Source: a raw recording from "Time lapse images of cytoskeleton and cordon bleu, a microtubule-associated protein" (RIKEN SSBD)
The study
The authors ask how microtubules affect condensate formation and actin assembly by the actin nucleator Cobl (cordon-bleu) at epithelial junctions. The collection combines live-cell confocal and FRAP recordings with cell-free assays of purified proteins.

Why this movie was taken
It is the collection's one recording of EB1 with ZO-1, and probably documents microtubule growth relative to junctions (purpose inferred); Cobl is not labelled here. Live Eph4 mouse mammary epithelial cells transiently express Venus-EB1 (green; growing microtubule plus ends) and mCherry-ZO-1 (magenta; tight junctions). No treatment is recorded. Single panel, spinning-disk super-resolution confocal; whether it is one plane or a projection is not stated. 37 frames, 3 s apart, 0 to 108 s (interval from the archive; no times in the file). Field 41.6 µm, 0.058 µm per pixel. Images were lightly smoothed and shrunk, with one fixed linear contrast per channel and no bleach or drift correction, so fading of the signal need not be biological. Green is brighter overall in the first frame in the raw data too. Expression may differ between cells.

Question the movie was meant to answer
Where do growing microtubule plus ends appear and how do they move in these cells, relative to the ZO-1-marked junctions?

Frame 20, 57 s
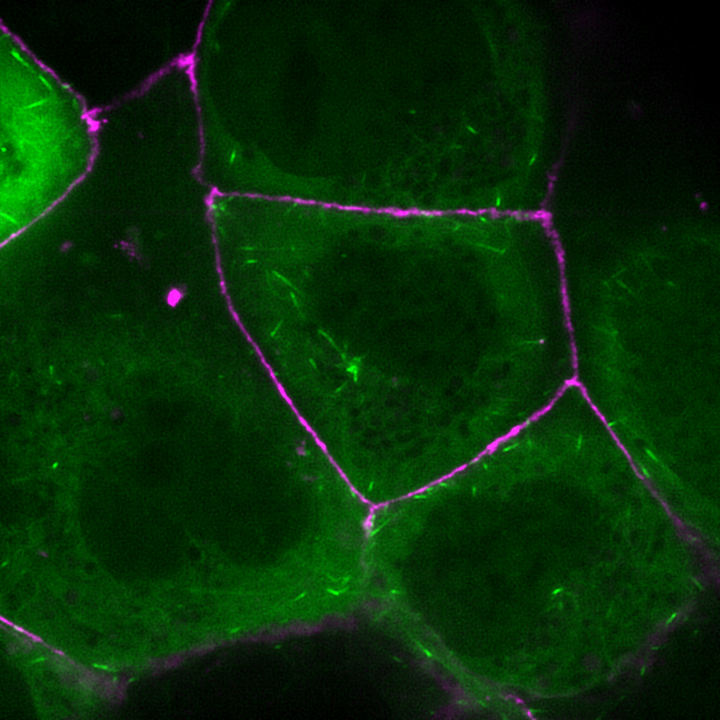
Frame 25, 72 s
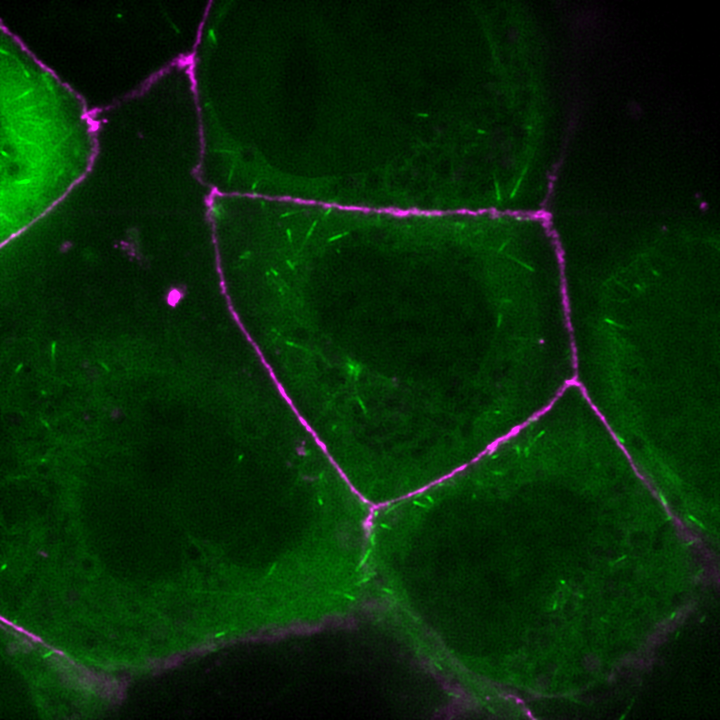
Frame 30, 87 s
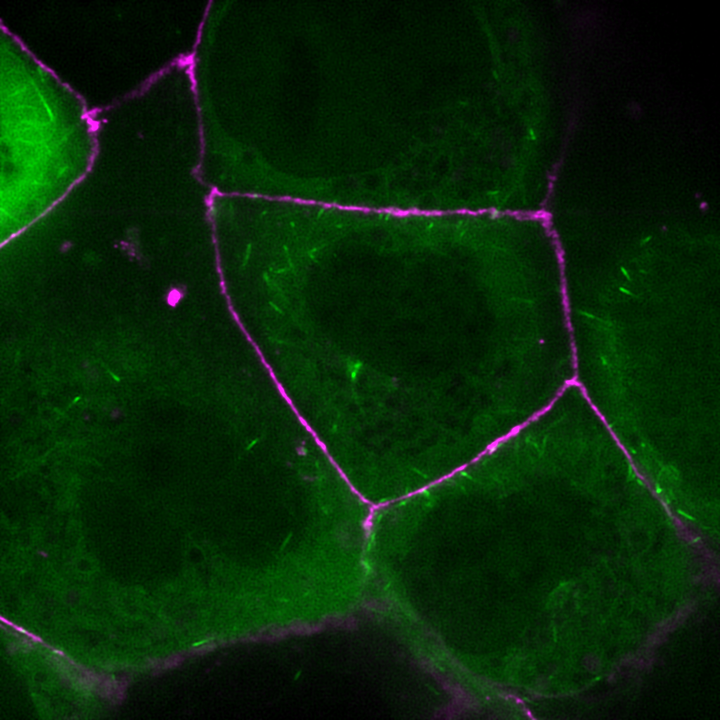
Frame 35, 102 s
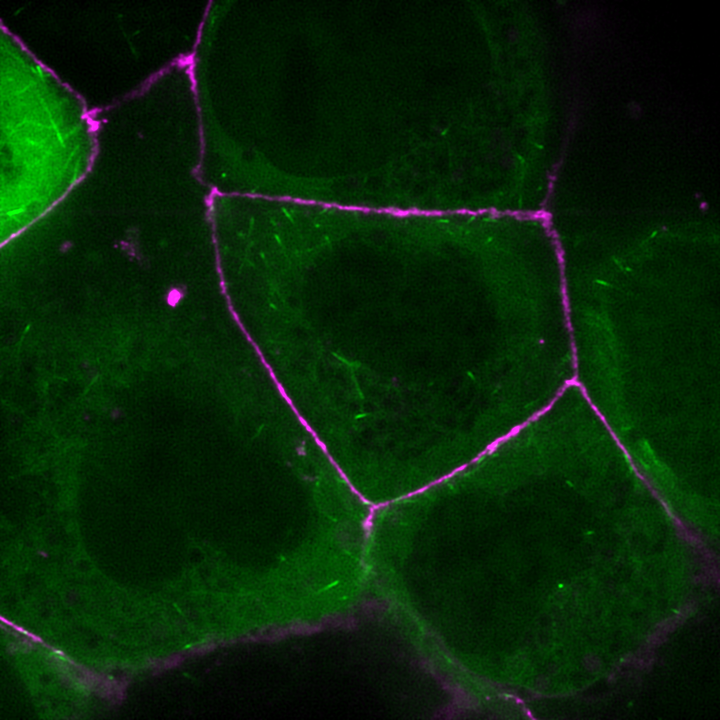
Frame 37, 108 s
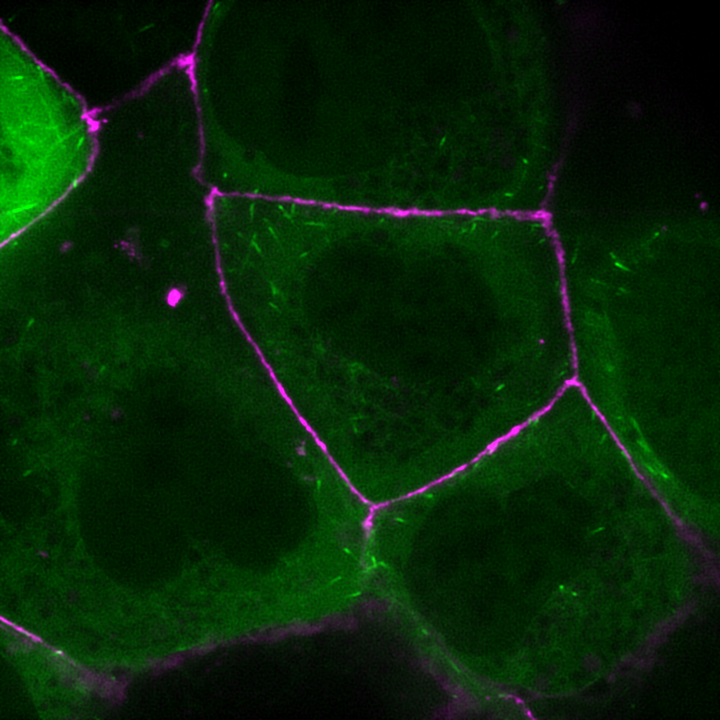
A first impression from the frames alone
Ends creep along the junction toward the same vertex in two separate episodes, at the slow end of the speed range. Frames: EB1 dashes or spots lie on or directly beside the ZO-1 line and shift toward the lower vertex at about 0.12 µm/s (57-72 s) and 0.1 µm/s (90-102 s), as measured in the notes; some ends elsewhere reach about 0.2-0.25 µm/s. EB1 on the line outlasts the steep cytoplasmic dashes, which thin after about 84-87 s. Established: EB1 marks growing ends, and cingulin is reported to join apical microtubules laterally to tight junctions (cited in the notes). Inference: the junction may act as a slow, directional track, which could bias delivery toward tricellular vertices. Only a few ends were followed, so both the direction and the speed difference need statistics.

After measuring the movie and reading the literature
Growing microtubule ends run along a cell border
In cultured mouse mammary cells the growing tips of microtubules ran along one cell border, 8 of 9 tracked tips towards the same corner, but no slower than tips elsewhere and without such a one-way bias on the other borders.

What would be needed to call this border a directional track came out against it or cannot be run. The bias does not recur on the two other well-populated borders. A source-position account does not beat random foci (p=0.25). No other movie has EB1, and cingulin loss, tubulin speckles, a centrosome marker and a live ZO-1 channel are absent.

What is seen is plain. EB1-marked plus ends run along the border between the central cell and its lower neighbour, 8 of 9 tracked ends towards the lower vertex. Only 3 of the 8 come within 1 µm of that vertex or pass it; four start near the other one. The lead end of the first episode moves at 0.118 µm/s; the other fitted ends near the line towards this vertex, both second-episode ends included, at 0.054-0.068. Two clear ends move away. Ends run towards the vertex from the first frames and nearly continuously from frame 17, so these are not two discrete episodes.

The ends are not slow. Junction-parallel tracks have a median of 0.066 µm/s (n=22) and tracks far from traced borders 0.073 (n=154), p=0.73; the interval for the difference is -0.019 to 0.020. The tracker recovered 123 of 125 inserted dashes at up to 0.25 µm/s. The fast ends used for comparison are two of 216.

How ends come to lie on the line is only partly seen. The lead dash turns from oblique to parallel between frames 16 and 22. Of 23 border-following tracks, five turn in, two turn out, and most are already shallow. What sets the direction is untested.

Could the data themselves produce it? All 37 frames are present, and drift is at most 0.45 pixel, so neither excerpting nor drift makes the motion. But ZO-1 is one still repeated in every frame, and it is not stated whether images are one plane or a projection. Ends at another height could look as if on the line, and tilt could lower apparent speed. 'On the line' holds at roughly 0.1-0.5 µm in the image plane only. The border was chosen because it looked biased.

The behaviour is known. In fly epidermis EB1 ends zip along cell borders at shallow angles (PMC5093320); in chick neuroepithelium EB3 comets bend and run along the junctional actin cable (PMC5653239). What is left is a bias on one border of one field, of unknown cause. The source paper could not be read.

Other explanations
1) The junction is a polarised track steering ends to a tricellular vertex. For: 8 of 9 tracks on this border; the central-cell side also runs to V1 (weight 92 vs 1). Against: only 3 of 8 come near V1; balanced directions on the top and right-lower borders; border chosen after seeing it. About 0.1.
2) The bias is microtubule origin (deflection away from the focus). For: lower cell 79% away, 5 of 6 cell-border pairs above half. Against: no better than random foci, p=0.25; the central cell on this border gives 38%. Cannot tell; this is part of the main explanation only as a possibility.
3) Chance clustering of few ends from one local bundle. Not excluded with 9 dependent ends. Also compatible with the main explanation.
4) The junction slows growth. Against: interval -0.019 to 0.020 µm/s around no difference. About 0.05; a small slowing is not excluded.
5) Sliding of intact microtubules. Untestable without speckles; about 0.1.
6) Mislinked dashes. Against: ridges over 6-12 frames, controls recovered, though controls were isolated dashes placed at random, not crowded on a border. About 0.05.
7) Drift: excluded.

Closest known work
NEAREST: PMC5093320 (Gomez 2016, opened): EB1-GFP with E-cad-mCherry in Drosophila epidermis; ends zip along the cell border or undergo catastrophe depending on angle (zipping mostly <30°), with no planar-polarised difference. Same: border-following growth, filmed every 2.65 s. Different: fly, adherens marker. Left as new: only the one-way bias on one mammalian border, unexplained and unreplicated.
PMC5653239 (opened): EB3-GFP comets in chick neuroepithelium leave the centrosome, bend at the periphery and run along the actin cable/adherens junctions. Same behaviour; different tissue and marker.
PMC6195624 (opened): cingulin mediates side-by-side association of apical microtubules with tight junctions; no EB1 dynamics in the passages read.
PMC7809799 (opened): apical microtubules associated with LUZP1 and tight junctions in Eph4 cells; immunostaining in the passages read.
PMC10184829 (opened): abstract says paracingulin recruits CAMSAP3 to tight junctions; no EB1/EB3 or comet text matched.

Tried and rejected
Geometry account of the direction: looked good at 73%, failed against random foci (p=0.25), so withdrawn as the explanation. Deflection as the usual route: 5 of 23 tracks turn in, 2 turn out, so kept only as seen in some. Red-channel drift: meaningless because ZO-1 is a repeated still; replaced by green registration. Worry that the tracker misses fast ends: rejected by inserted dashes, 123 of 125 recovered. The tracker gives 601 tracks, 216 directed; only directed ones were compared. No significance is claimed for 8 versus 1: ends are few, dependent, and the border was chosen after seeing it. 'Two episodes' and 'slow end' dropped. Search for tricellular targeting of plus ends returned nothing relevant.

